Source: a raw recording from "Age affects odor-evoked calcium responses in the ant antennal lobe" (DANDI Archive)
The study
The authors image odour-evoked calcium signals in the antennal lobe of living clonal raider ants (Ooceraea biroi), and ask whether odour coding differs between young, nurse-like ants (about two weeks old) and older, forager-like ants (about two months old). Ants receive five general odorants and two alarm pheromones, at 3% or 48%.

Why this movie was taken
It is one recording of many in that collection, not chosen for what it shows. An 18-day-old worker (line B; ie1-DsRed, ObirOrco-QF2, 15xQUAS-GCaMP6s) was given 48% propionic acid, triggered from 2.4 to 7.4 s. GCaMP6s reports calcium in Orco-positive olfactory sensory axons in the glomeruli. Right lobe; up is lateral, right is anterior. Two-photon, 40 volumes 1.21 s apart, 0 to 47.18 s; 0.385 µm per pixel. Top row: mean of 4 planes 25-70 µm deep; bottom: 4 planes 85-130 µm deep. Left: fluorescence, contrast fixed separately for each row. Right: dF/F against the first 3 volumes (dark grey none, brighter a rise, black a fall). Only 8 of 33 planes are used, so some glomeruli are missed. Aligned in x and y only: depth shifts can cause flicker or bright and dark mottling, and bleaching slow dimming.

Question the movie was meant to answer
Does fluorescence in the lobe change around the odour pulse, and if so where, when and in which direction?

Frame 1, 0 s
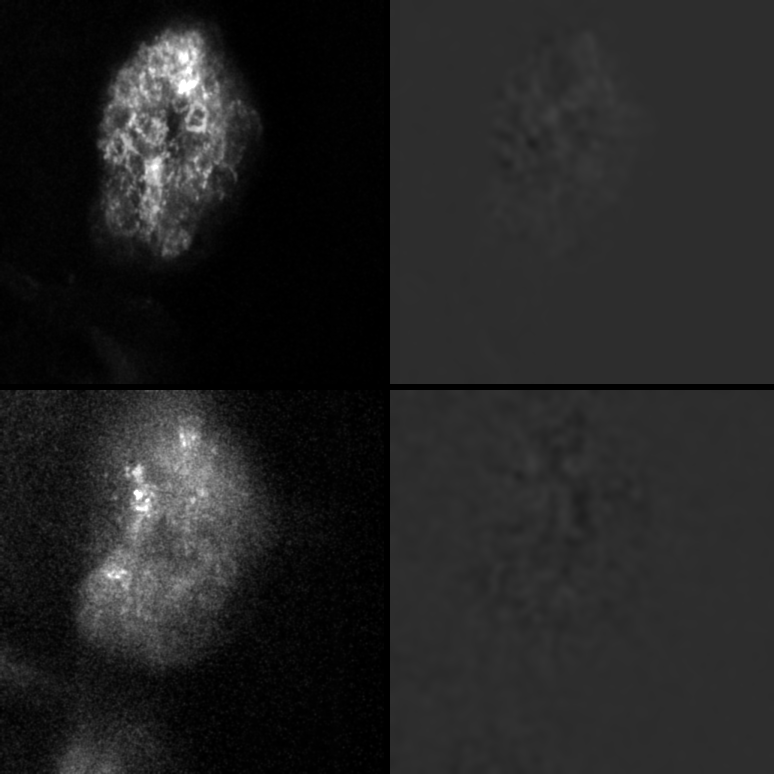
The antennal lobe is at rest before the odour arrives, and the Orco-positive sensory axons show their baseline calcium. Each olfactory neuron in the antenna typically uses one odorant receptor paired with the co-receptor Orco. When odour opens this cation channel, the neuron depolarises and fires, and calcium enters its axon terminals in the lobe. Axons sharing a receptor generally converge on one glomerulus, where they contact projection neurons and local interneurons, so an odour's identity is carried by which glomeruli become active.

In the shallow planes, GCaMP6s outlines packed glomeruli, several as bright rims around dimmer cores. This fits the hymenopteran pattern of sensory terminals concentrated in the glomerular cortex. The deeper lobe is hazier, with a few bright clusters; scattering blurs it. Resting brightness mixes axon density, reporter expression and calcium, so bright glomeruli are not necessarily active.

dF/F is nearly flat at both depths, with only fine mottling, as expected for a volume that belongs to its own baseline. The pulse will test which axons respond to concentrated propionic acid. In flies, many acids are detected by ionotropic receptors that do not need Orco, so the response here may be sparse, and unlabelled neurons could respond unseen.

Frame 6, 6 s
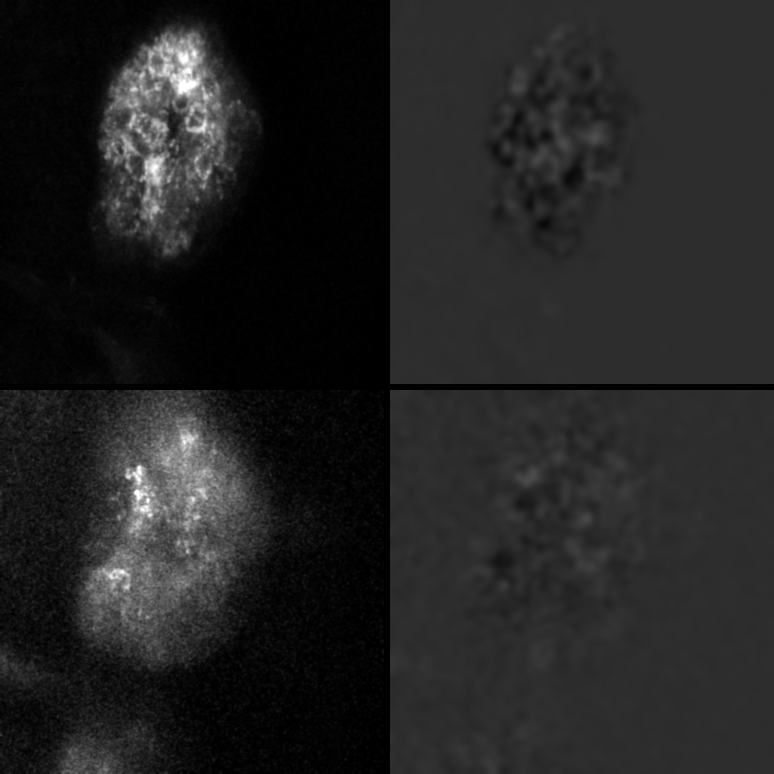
About 3.6 s into the odour pulse, the Orco-positive axons show only small calcium-like changes, with no isolated glomerular response. From about 4 to 6 s a mosaic of rises and falls grows across the lobe. Falls slightly dominate in the shallow planes, while the deep planes briefly lean toward rises. The patches are mostly finer than a glomerulus and sit side by side, as expected if the brain shifted slightly in depth. The deep clusters also change shape, and puncta appear near the middle of the lobe, which supports movement. The ant may have moved in response to the odour, but that is a guess.

Two shallow spots are candidate responses: one beside the anterior ring-like glomerulus and one on the brightest glomerulus, in the posterior centre. Averaged over each, dF/F reaches 12-16% at 5 s and is about 7-13% at 6 s. This animal shows a similar rise at both places when given the alarm pheromone 4-methyl-3-heptanone, but not in another propionic acid recording, so it is probably movement or something common to trials. The falls could include odour-suppressed firing, but their texture makes that hard to claim yet. If either spot is an odour response, it should decay after the odour ends; a displacement could persist.

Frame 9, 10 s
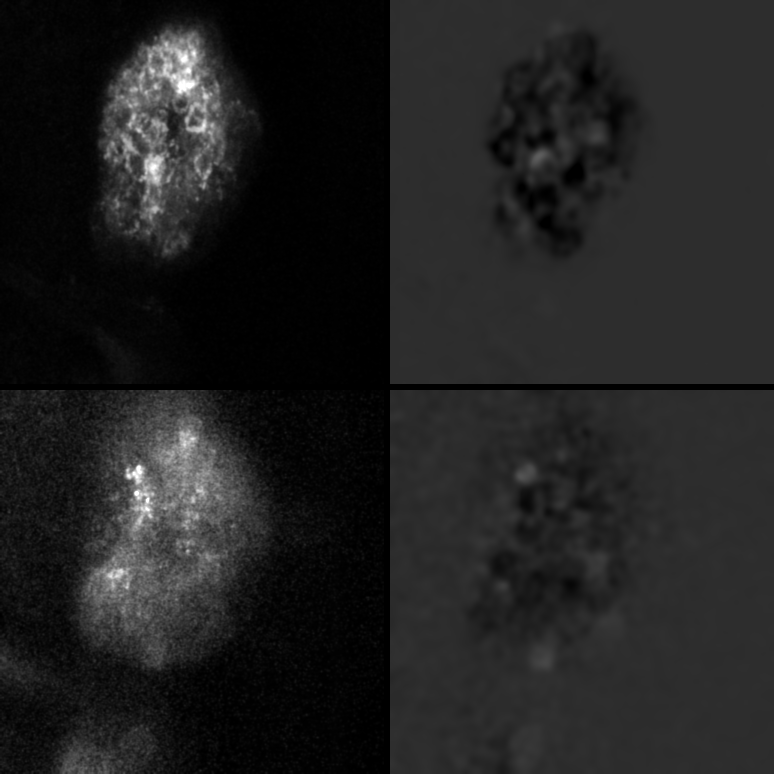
The lobe's Orco-positive axons now lose fluorescence together, in a fall that begins late in the pulse and deepens after the odour ends at 7.4 s. In the shallow planes the typical patch of lobe is 4% below rest at 6 s, 7% at 7 s and 12% by 10 s; the deep planes follow, reaching about 9%. Less calcium from suppressed firing would do this, and in flies odours can silence the basal firing of sensory neurons (PMC5676773). Acid reaching the tissue could also dim a GFP-based sensor, and glomeruli sliding out of the planes would darken too. The fine patchwork shows that movement contributes, but a fall in nearly every patch suggests something more general. Bleaching should not wait until late in the pulse.

Against this dimming, the brightest glomerulus, in the posterior centre of the shallow lobe, stands out as a compact rise of 10-14%. It is the best-placed candidate for a calcium rise, though darker neighbours suggest that it may be moving into the planes. The anterior shallow patch nearly vanishes at 7-8 s and is faint again at 10 s, which favours movement. A patch at the medial edge of the deep lobe brightens by 8 s, but tissue outside the lobe, farther medial, brightens as well.

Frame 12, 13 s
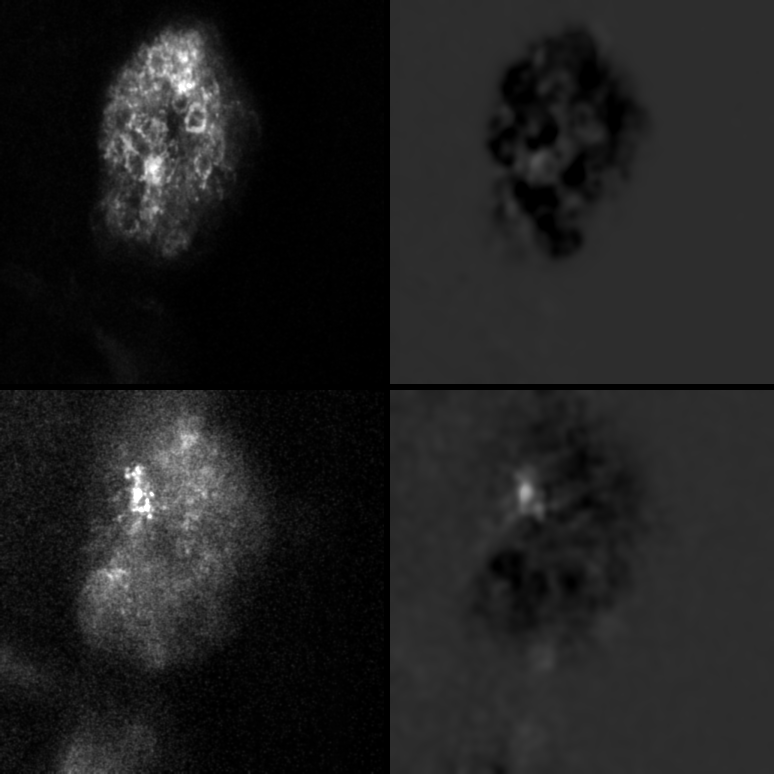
The Orco-positive axons are still losing fluorescence across the whole lobe 5-6 s after the odour ended. By 13 s the typical patch is about 19% below rest in the shallow planes and 15% in the deep ones, and almost none of the shallow lobe is spared. Yet most glomerular outlines remain recognisable, so much of this looks like a shared dimming laid over a modest shift in depth. Suppressed firing, acid acting on the sensor, or movement toward dimmer depths could produce it. Other recordings of concentrated propionic acid, in this ant and two more, also darken by about 15-27% at this time, while the alarm pheromone in this ant gives a much smaller fall apart from brief dips. That suggests a link to the odour without showing which cause is at work.

The one strong rise grows from 11 to 13 s in a punctate cluster on the posterolateral side of the deep lobe. At 10 s part of this spot was below baseline, beside a small rise. The puncta now look brighter and more compact, as if different parts of the cluster had entered the sampled planes; a delayed or spontaneous calcium rise remains possible. The brightest shallow glomerulus stays above baseline, and the medial deep patch fades slightly.

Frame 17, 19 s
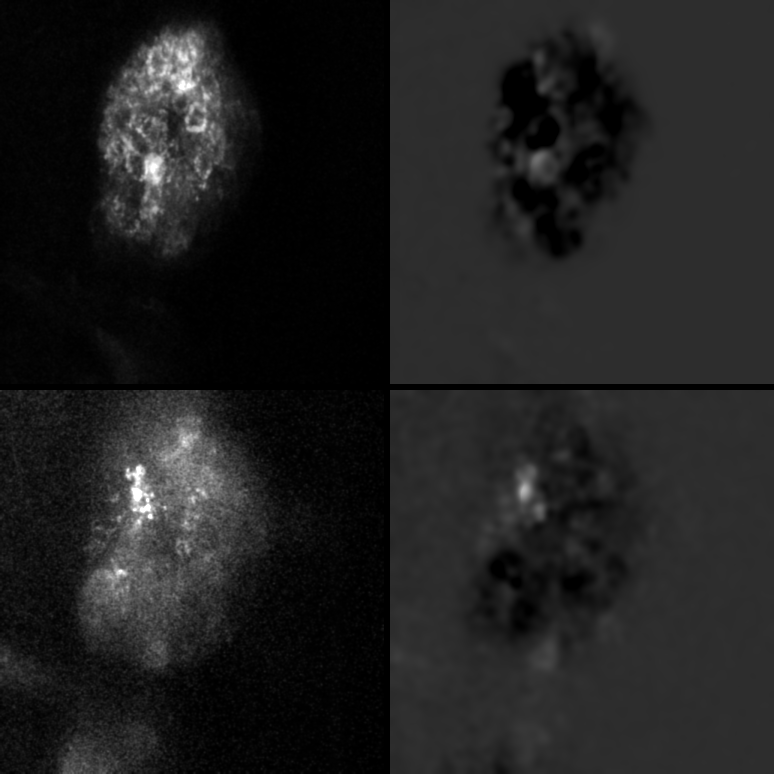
The lobe-wide dimming levels off, and the Orco-positive axons stay well below rest almost 12 s after the odour stopped. The shallow fall flattens near 20% from about 15 s, which a steady bleach would not do. A brief extra dip passes through the deep planes at 17 s and the shallow planes at 18 s and largely reverses by 19 s. A ring-shaped glomerulus at the posterior edge of the shallow lobe shows more clearly at 18 s and then breaks up, so this dip looks like a short movement. The lasting fall could still include suppressed firing or an effect of acid on the sensor.

The deep punctate cluster holds its rise from 13 to 19 s. GCaMP6s signals from a brief burst usually fade within seconds, so this plateau fits displaced axons better than an odour response, though sustained firing is not excluded. The brightest shallow glomerulus is also still raised, by about 20%, while its neighbours deepen into rounded, glomerulus-sized falls, as if glomeruli were entering and leaving the planes. New puncta appear in the middle of the deep lobe by 18-19 s, again supporting depth movement. The medial deep patch persists, so its slight fade by 13 s was not the start of a calcium decay.

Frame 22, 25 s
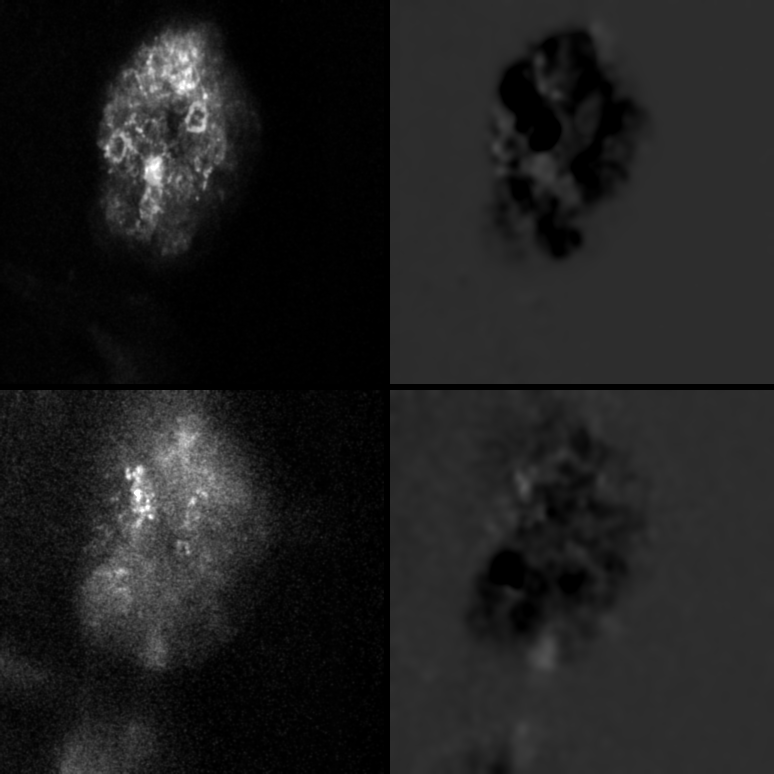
The Orco-positive axons still show no recovery toward baseline 18 s after the odour ended, and different glomerular outlines are coming into view. The overall dimming no longer deepens steadily: it holds near 20% in the shallow lobe, with a further dip in the deep planes at 24 s and the shallow planes at 25 s. At 25 s a ring-shaped glomerulus at the posterior edge of the shallow lobe sharpens to its clearest so far, while falls on the posterolateral and anterior sides merge into larger areas and the brightest glomerulus loses most of its rise. A calcium change would alter the brightness of terminals already in view; a newly resolved rim fits better with a different depth being sampled.

The deep punctate cluster loses most of its rise between 19 and 25 s. Slow calcium clearance could contribute, but a nearby posterior group of bright puncta dims to a strong fall over the same period, and small ring outlines sharpen mid-lobe. Movement in depth, with some bleaching, probably explains these together. The medial deep patch persists without clear decay, which further weakens it as an odour response.

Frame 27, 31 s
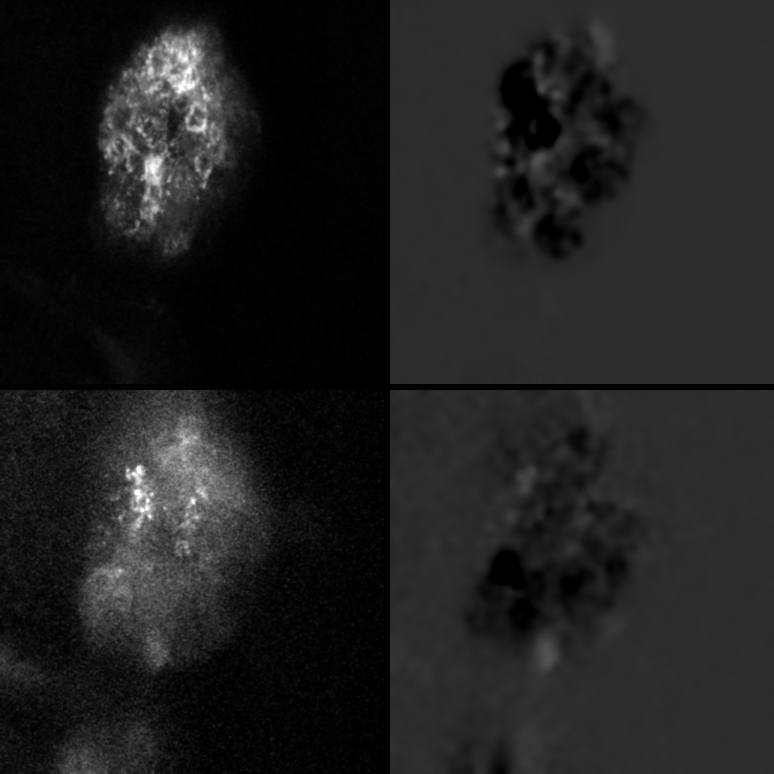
The Orco-positive axons show no new calcium response. Instead the lobe seems to move back and forth in depth on top of its earlier drift. By 27 s the anterior shallow falls break into smaller patches, partly return at 29 s, and break up again by 30-31 s. The ring-shaped posterior glomerulus loses its clean outline at 27-28 s, regains some of it at 29 s and is a tangle of fragments by 31 s. Terminals across separate glomeruli switching together within one volume, without odour, fit a moving brain better than calcium, which GCaMP6s would report as a quick rise and slower decay. Muscle contractions or haemolymph pumping could cause it, but neither is visible here. So the sharper ring at 25 s was probably one position in this movement, not steady progress to a new depth.

The posterolateral shallow fall, the deep posterior fall and the medial deep rise all persist, so the lobe has not returned to its starting position, and bleaching may add to the falls.

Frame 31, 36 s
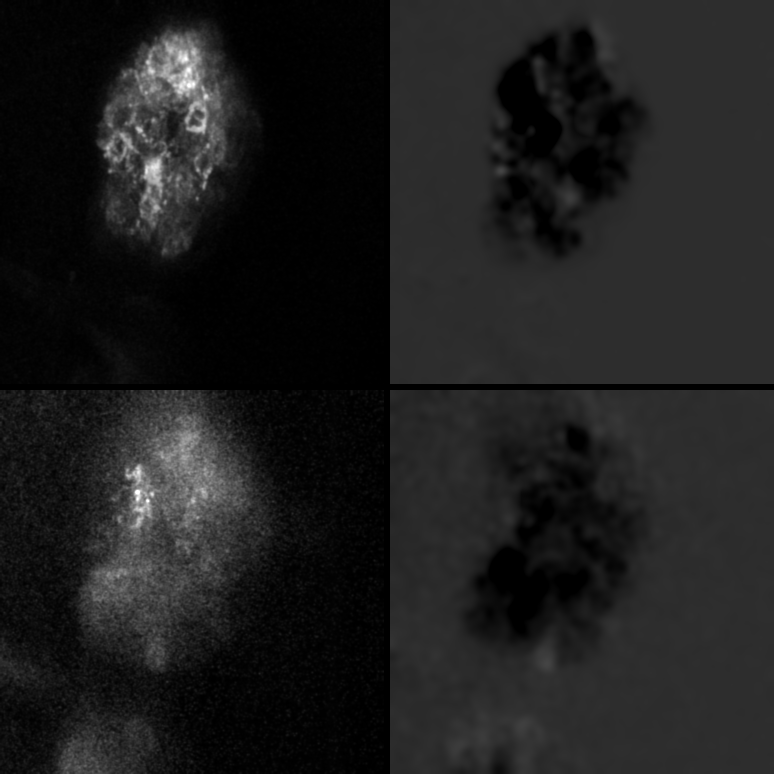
The Orco-positive axons still show no new calcium response; the lobe's back-and-forth movement continues and reaches an extreme at 36 s. In the deep lobe, the posterolateral punctate cluster and a small mid-lobe ring fade at 33 s, return at 34 s and fade again by 36 s, when the falls spread and merge. At 36 s the ring-shaped glomerulus at the posterior edge of the shallow lobe is crisp again, much as it was at 25 s. The same outlines reappearing support the brain revisiting similar depths.

Also at 36 s, the brightest shallow glomerulus drops within one volume from about 17% above baseline to 18% below it. GCaMP6s does not usually lose so much signal so abruptly through calcium decay, and the whole lobe darkens with it, so its long rise probably depended largely on position. Tissue outside the lobe, farther medial, brightens at the same moment. Bleaching alone cannot produce these opposite changes, and Orco axon calcium would not obviously explain them, but a depth shift could. The medial deep patch weakens with the rest of the deep lobe, so its brightness probably depends at least partly on position too. The posterolateral shallow and posterior deep falls persist throughout.

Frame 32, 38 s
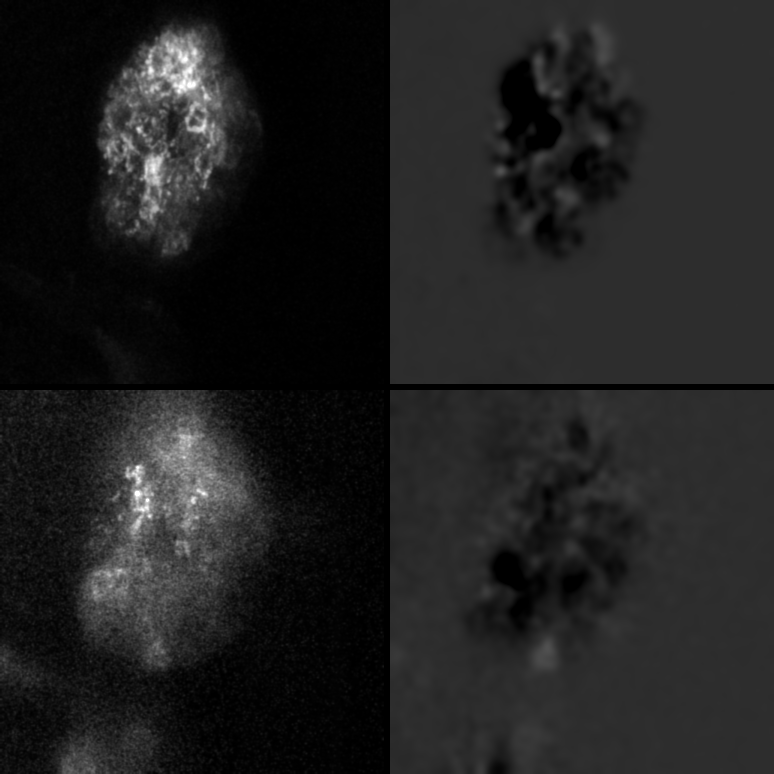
The lobe swings back from its 36 s extreme, and the Orco-positive axons again show no sign of a separate calcium response. Within about one volume, the merged deep falls shrink and break up, a line of puncta and a small ring outline reappear mid-lobe, and a cluster on the posterior side sharpens. In the shallow lobe, the ring-shaped posterior glomerulus breaks into fragments while the anterior falls ease. Tissue outside the lobe loses much of its brightening as the lobe recovers, reversing the 36 s pattern. Such opposite changes fit a return in depth better than synchronous firing across many glomeruli, and bleaching cannot restore signal.

The medial deep patch brightens again with the rest of the deep lobe, which strengthens the view that position sets at least part of its signal. The posterolateral shallow fall and a smaller core of the posterior deep fall remain, so the rebound does not restore the starting position; bleaching may contribute to what is left.

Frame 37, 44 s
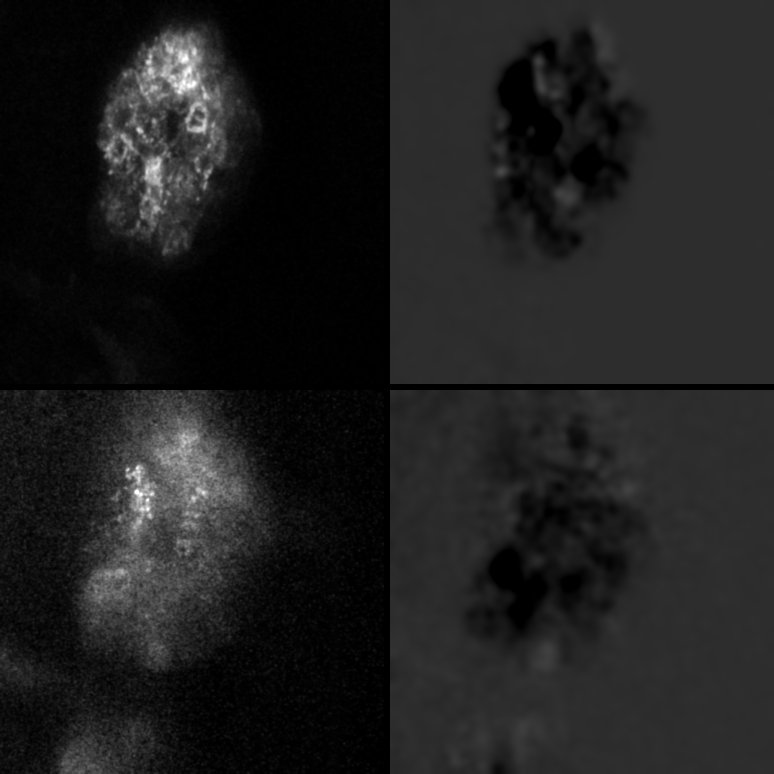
The lobe goes through two more apparent swings in depth, and its Orco-positive axons still show no separate calcium response. The ring-shaped posterior glomerulus re-forms at 40 s, breaks into fragments at 41-42 s and is crisp again at 44 s. The whole lobe moves with it: the anterior shallow falls and the overall dimming deepen at 40 s, ease at 41-42 s and deepen again by 44 s, when the deep falls also spread, the medial deep patch weakens and tissue outside the lobe brightens slightly. The 44 s state repeats the 36 s combination, so the brain is probably returning to a similar depth. The irregular timing could come from muscle or haemolymph movements, though neither is visible.

At 41-42 s a small rise appears beside the anterior ring-like glomerulus, roughly where I suspected an odour response at 4-6 s, and it is gone by 44 s. Its return without odour, in step with the other structures, makes that early candidate more likely to be movement, though a brief spontaneous calcium rise remains possible.

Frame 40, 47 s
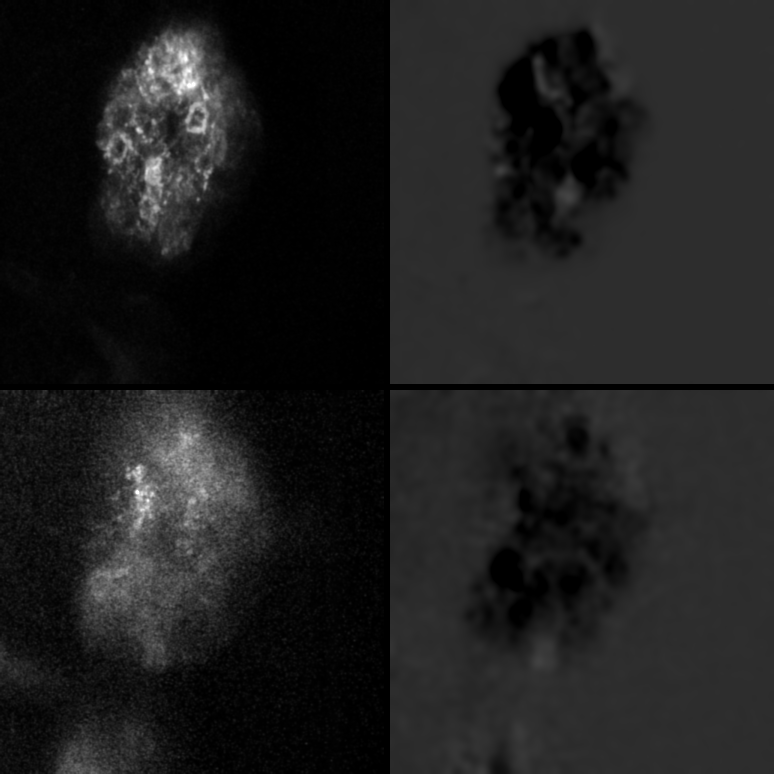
The Orco-positive axons end the recording dimmer than at rest and without a separate calcium rise, 40 s after the odour stopped, as the lobe completes one more apparent swing in depth. The ring-shaped posterior glomerulus breaks up at 45-46 s and is crisp again at 47 s. In step with it, shallow falls ease and then merge, while the medial deep patch and mid-lobe puncta brighten and then weaken. The posterior deep fall stays split at 47 s although the ring has returned, and a small lateral deep fall strengthens, so the brain probably tilts or deforms as well as shifting.

Across the movie, no local rise in these planes combines odour-locked onset with decay; the longest, on the brightest shallow glomerulus, ended in an abrupt lobe-wide shift at 36 s. The dimming that spread from late in the pulse to about 15 s never recovered. It could be lasting suppression of firing, acid acting on the sensor, or a brain that did not return to its starting position; bleaching may now add to it. A weak response could be hidden by movement. Propionic acid may also act on Orco-independent neurons, as acids often do in flies, or on glomeruli in unsampled planes, so this does not show that the ant failed to detect it.

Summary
Odour opens receptor-Orco channels in antennal neurons, and the resulting firing brings calcium into their axon terminals, so the active glomeruli encode the odour. Here GCaMP6s outlined resting glomeruli, many with rim-concentrated terminals. During the 2.4-7.4 s propionic acid pulse, small rises and falls appeared from about 4 s. Then almost the whole lobe dimmed: the shallow planes were typically about 4% below rest at 6 s, 12% at 10 s and 20% by 15 s, and the deep planes 15% by 13 s, with no lasting recovery. The brightest shallow glomerulus instead rose 5-20% from about 4 s and stayed mostly raised until an abrupt drop at 36 s. A deep posterolateral punctate cluster rose from 11 to 13 s, held to 19 s and lost most of its rise by 25 s; a medial deep patch, visible from about 8 s, persisted. Brief extra dips at 17-18, 24-25, 36, 40, 44 and 47 s came with a crisper posterior ring, which broke up between several of them. These coordinated swings fit a lobe moving in depth.

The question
Partly. Fluorescence clearly changes, and the main change is a lobe-wide fall that starts during the pulse, reaches both depths by 10 s, levels off near 15 s and largely remains at 47 s. Three other recordings of 48% propionic acid, one from this ant and two from other ants, fall by about 15-27% at 13-16 s; 4-methyl-3-heptanone in this ant falls by about 11% or less, apart from a brief dip, and 3% 3-hexanone in an older ant by less still. The timing and repetition suggest a link to the odour, from very few recordings. Suppressed firing, acid dimming of the sensor and odour-triggered movement could each explain it; bleaching alone does not fit the delayed start and plateau. No local rise shows odour-locked onset with decay. The early rises in two shallow spots also appear with the alarm pheromone in this ant and not in its other propionic acid recording, and the later rises shift with the outlines, so movement explains them better. The movie establishes no excitatory response, and cannot exclude a weak one or activity in unsampled glomeruli or Orco-independent neurons.

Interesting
1. Concentrated propionic acid may suppress or dim most Orco axons together. In flies, odours can silence basal firing of sensory neurons (PMC5676773), but acidification of the axons could look the same. I am fairly confident of the fall, not of its cause. A calcium-insensitive reporter, a pH reporter, other acids and blank-air trials would separate them.

2. The lobe appears to move irregularly in depth, with similar states returning at 36, 40, 44 and 47 s. Brief dips also occur with the alarm pheromone in this ant, so they need not be odour-driven; muscle contraction or haemolymph pumping could cause them. I am fairly confident of movement, but not of its cause. Faster full-depth imaging with muscle recording would test it.

3. Some glomeruli have bright rims around dim cores; an anterior ring stays recognisable throughout. Sensory input may be confined to the cortex, leaving the core for other neurites. I am fairly confident of the rims in these planes, less so of the core's content. Co-labelling projection neurons and interneurons, or electron microscopy, would show it.

